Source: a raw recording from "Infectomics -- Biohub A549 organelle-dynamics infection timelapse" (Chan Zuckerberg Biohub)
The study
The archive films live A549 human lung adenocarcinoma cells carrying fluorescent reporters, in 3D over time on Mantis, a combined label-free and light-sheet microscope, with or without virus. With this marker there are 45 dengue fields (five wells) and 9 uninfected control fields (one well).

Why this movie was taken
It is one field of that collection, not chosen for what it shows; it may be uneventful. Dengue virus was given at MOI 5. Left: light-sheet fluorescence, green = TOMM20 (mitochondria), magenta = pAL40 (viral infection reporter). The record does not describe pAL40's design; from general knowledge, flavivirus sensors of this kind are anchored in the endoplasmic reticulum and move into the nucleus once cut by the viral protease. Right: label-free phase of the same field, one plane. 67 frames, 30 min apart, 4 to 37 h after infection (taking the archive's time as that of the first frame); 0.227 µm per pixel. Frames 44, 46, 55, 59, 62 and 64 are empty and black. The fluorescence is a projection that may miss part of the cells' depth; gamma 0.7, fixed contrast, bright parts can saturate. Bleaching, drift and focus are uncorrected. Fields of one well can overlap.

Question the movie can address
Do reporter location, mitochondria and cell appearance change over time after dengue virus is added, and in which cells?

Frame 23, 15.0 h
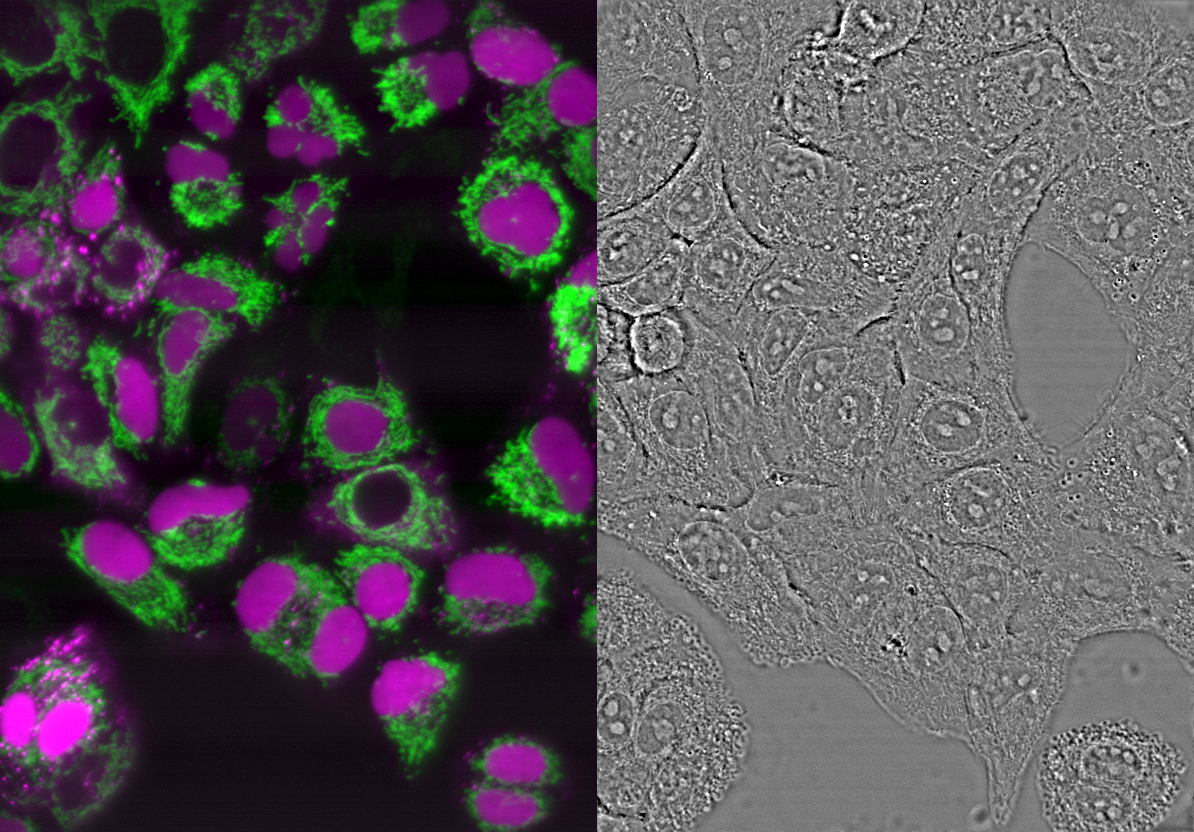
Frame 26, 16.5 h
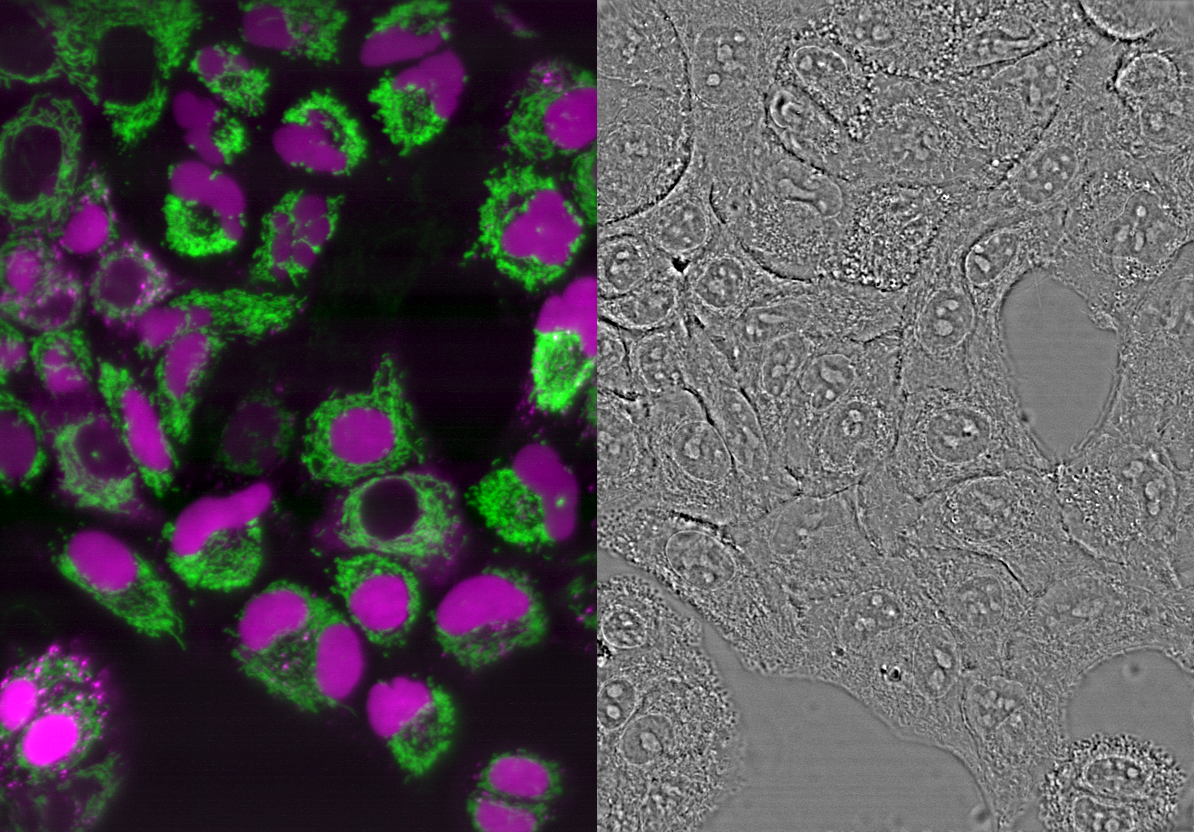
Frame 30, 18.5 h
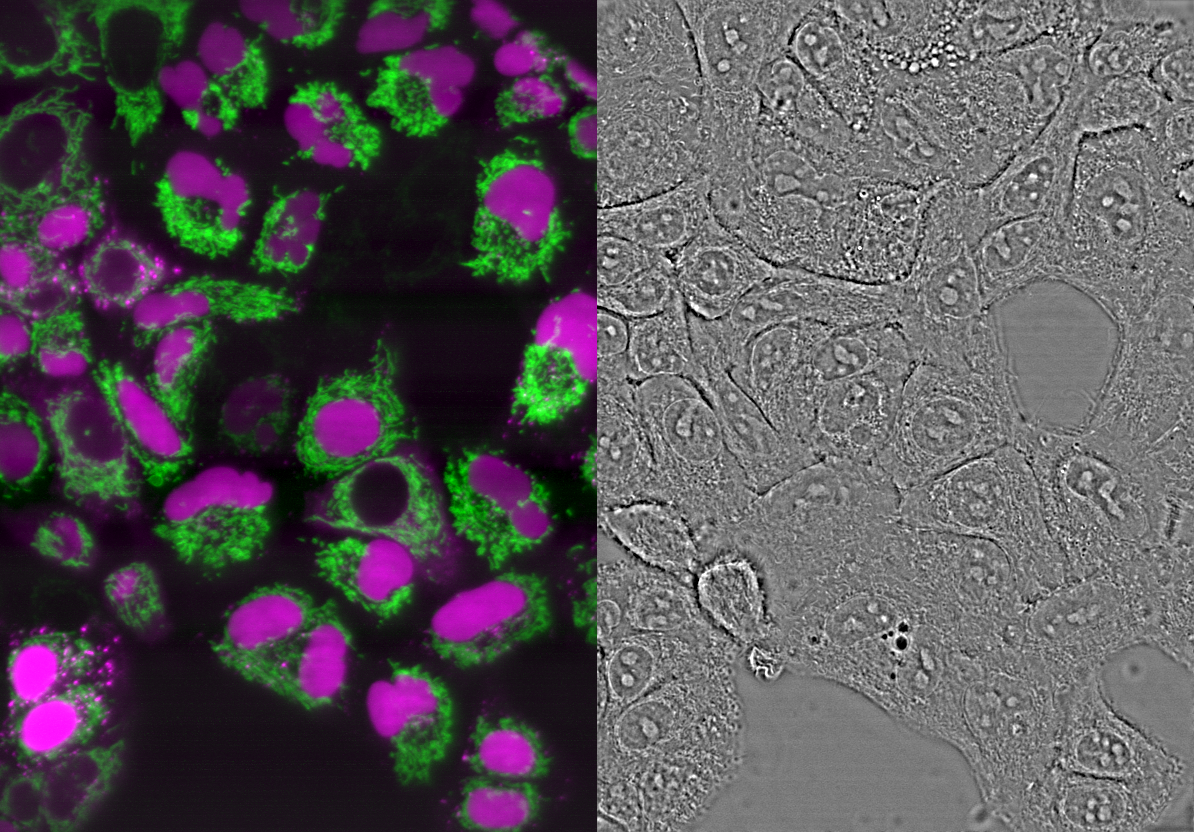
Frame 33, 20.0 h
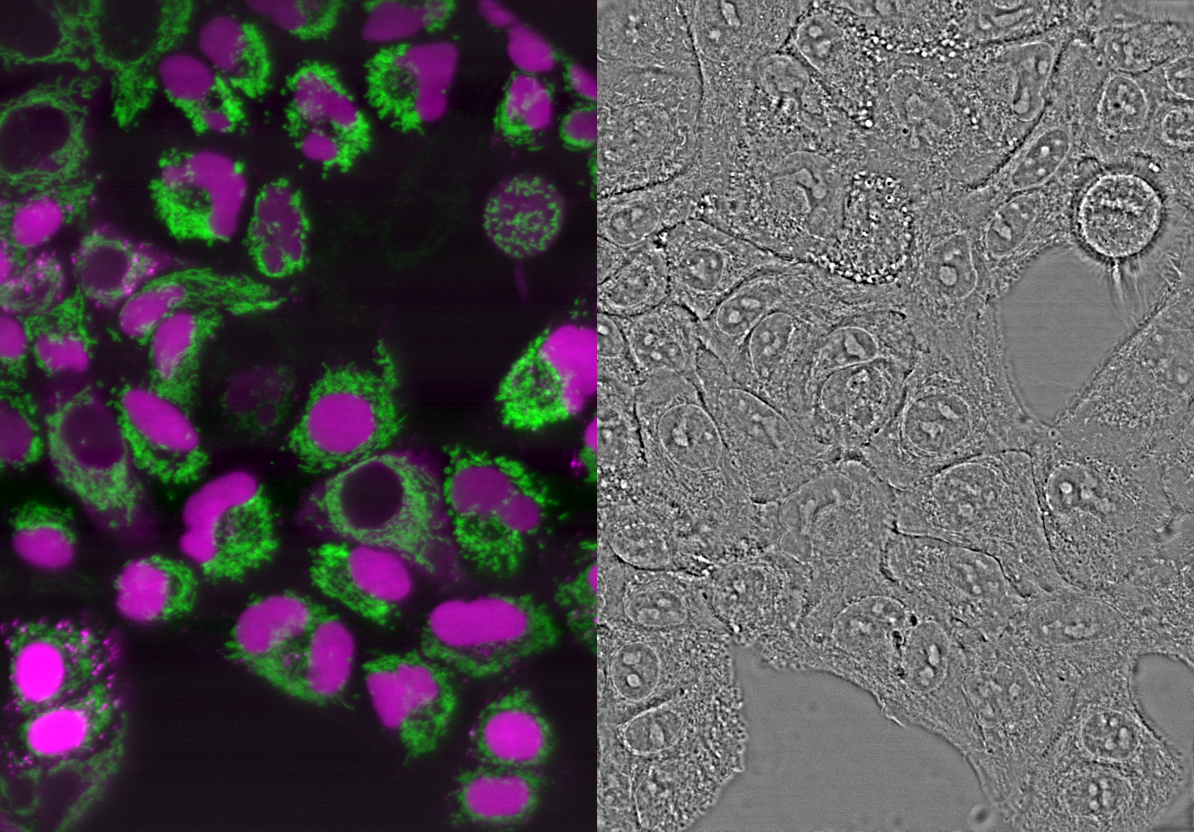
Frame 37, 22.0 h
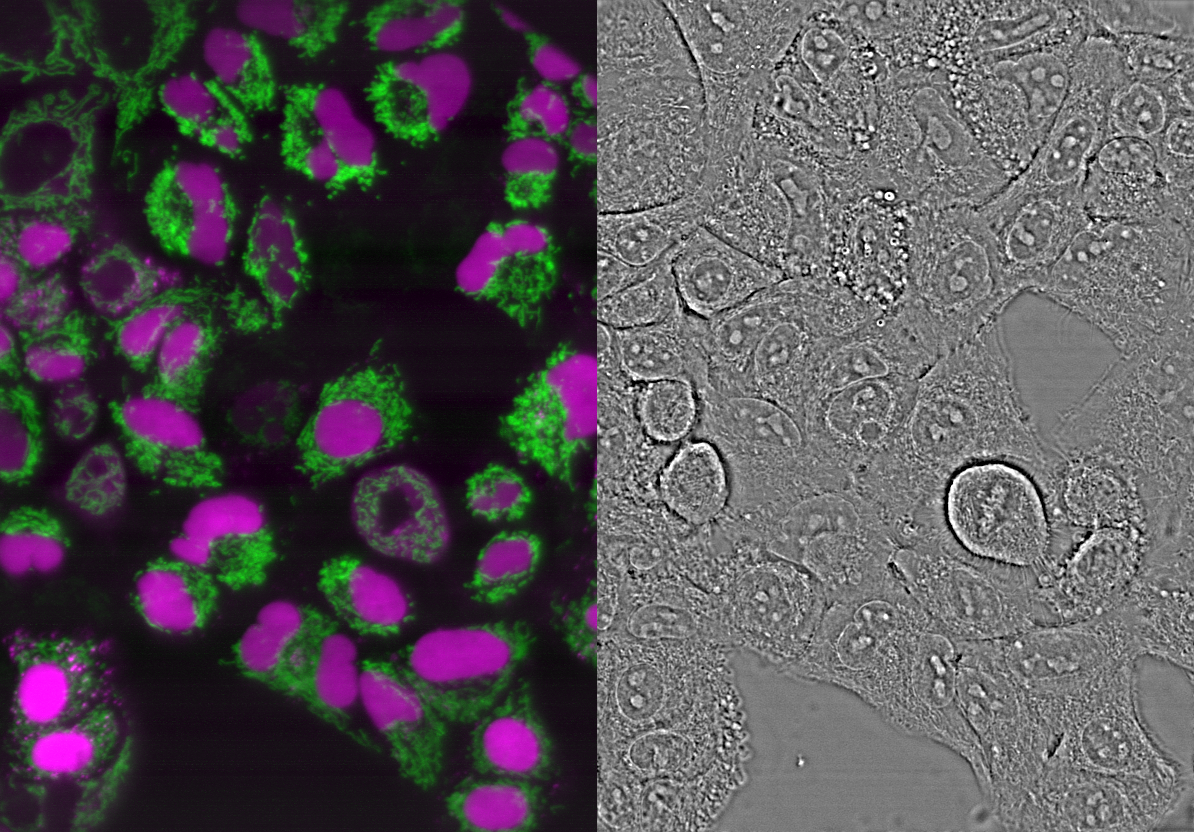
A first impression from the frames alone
No followed dark-nucleus cell visibly converts after the first wave, despite many hours beside positive and dying cells. Seen: visible conversions cluster between about 6.5 and 15 h. Cells still dark then, with their daughters, remain dark to 37 h while touching positive cells that bend, bleb and lyse. Established knowledge: flaviviruses release progeny within about a day, so a second round would be plausible in this window. Inference: the lack of secondary conversion is informative separately from initial escape. It could mean bystander interferon protection, shared receptor deficiency, superinfection-like block by low-level infection, or little infectious release in this culture.

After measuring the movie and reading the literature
Most dark cells stay dark; few convert late
Of 22 cells or cell units, in five dengue-treated fields, whose infection reporter looked off at 15 hours, 16 still looked off when the films ended at 37 hours, but two clearly switched on after 26 hours, so late conversion is uncommon rather than absent.

What cannot be tested comes first: there is no viral antigen stain, interferon readout or supernatant titre, so a dark nucleus is not proof of an uninfected cell, and a late conversion may be a slow first infection or a second round.

The first reader wrote that dark cells never convert after the early wave, and took this as informative. The description is mostly right for the main movie. Of six reporter-carrying lineages dark at 15 h, five stay dark to 37 h. The clearest is the lower stacked cell: its nucleus stays dimmer than its cytoplasm, it divides at about 22 h, and both daughters end at a ratio of 0.51, while the adjacent cell rises from 0.60 to 11 by the same measure. The sixth lineage is doubtful: one daughter of a left-side cell reaches about 1.5 in the last frames, with mitochondria moved to one pole. Its nuclear signal is only about a third above its 24 h value, and cells I call dark also show small rises, so I do not rely on it.

Across five dengue fields I counted by eye 22 dark cells or units at 15 h: 16 stayed dark, two converted at 17-19 h having been borderline, two rose weakly, and two converted clearly after 26 h. In B2 the ratio goes from 0.75 at 26 h to 6 at 37 h with nuclear signal rising from 66 to 251. In B4 one of two touching cells converts at about 31 h and the other stays near 0.3-0.4. Two of four other dengue movies show this and two do not. So 'no conversion' fails outside this field, but two cells are not a demonstrated wave.

Could the data processing have produced this? The projection mixes ER above and below the nucleus into the nuclear reading and may miss depth, which blurs ratios near 1; bleaching and fading cytosol inflate late ratios. Neither explains a nucleus that gains signal several-fold in B2. Weak cases remain exposed to both. Six late frames are empty, and the census used spaced frames.

The premise is also weak. Published A549 kinetics place half-maximal dengue release near 31 h and a related reporter needs 8-14 h to move in other cells, so a second round would barely begin before the film ends. Protection by interferon is established in A549 cells and may contribute here; it was not measured. Inherited resistance rests on one clean sister pair.

Most likely this is ordinary uneven infection with a small late tail. A frame-by-frame census of reporter-bright lineages in all 45 fields, longer imaging and an end-point viral stain would settle it.

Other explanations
1. Interferon-protected bystanders, as main cause, about 0.25. For: interferon before or early after infection protects A549 cells; 16 of 22 stay dark. Against: in B4 one of two touching cells converts and the other does not, which fits uneven protection only; no interferon readout. 2. Cell-intrinsic low susceptibility, about 0.15. For: both stacked-cell daughters stay dark. Against: one clean sister pair in the main movie is too few; no receptor readout. 3. Silent infection or sensor failure, about 0.05: ordinary mitochondrial rings speak against it, no viral stain exists. 4. Display or optical artefact as sole cause of the dark nuclei, about 0.05: neighbouring nuclei in the same frames are bright, but dim-reporter cells (upper left, lower-left corner, B4) can hide or delay visible conversion.

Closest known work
Nearest: PMC4697809 (opened, passages). Same: A549, dengue live imaging, uneven infection, about 40% of cells inferred uninfected at MOI 10, second-round spread and paracrine protection. Differs: reporter virus and interferon-gene reporters, low MOI and 72 h for live imaging. PMC9640912 (opened, passages): same kind of protease-released nuclear reporter, onset about 8 h, half-maximum about 14 h, no movement in mock; differs in U2OS cells, MOI 10, 20 h. PMC12336820 (not opened, seen in search): protease-activity reporter study. Left as new: only the per-cell late fate of 22 dark cells or units with this reporter at MOI 5, which is descriptive.

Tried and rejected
Automatic counts of bright nuclei: rejected, 13-24 objects were also counted in the uninfected well. Hand-placed cytosol points gave false N/C 1.07-1.21 for one stacked daughter because the point fell off the cell; the automatic annulus replaced them but is itself diluted by empty space or contaminated by neighbours (B2 second cell 1.10 at 19 h while visibly dark; A4 lower-left 1.21 at 24 h and B2 middle 1.22 at 18.5 h, positions read roughly from sheets), so images decided those cells. The census is by eye, so the denominator of 22 is approximate and touching or binucleate units count once or twice as they could be separated. Five of 45 dengue fields (one per well) and 1 of 9 control fields were examined.

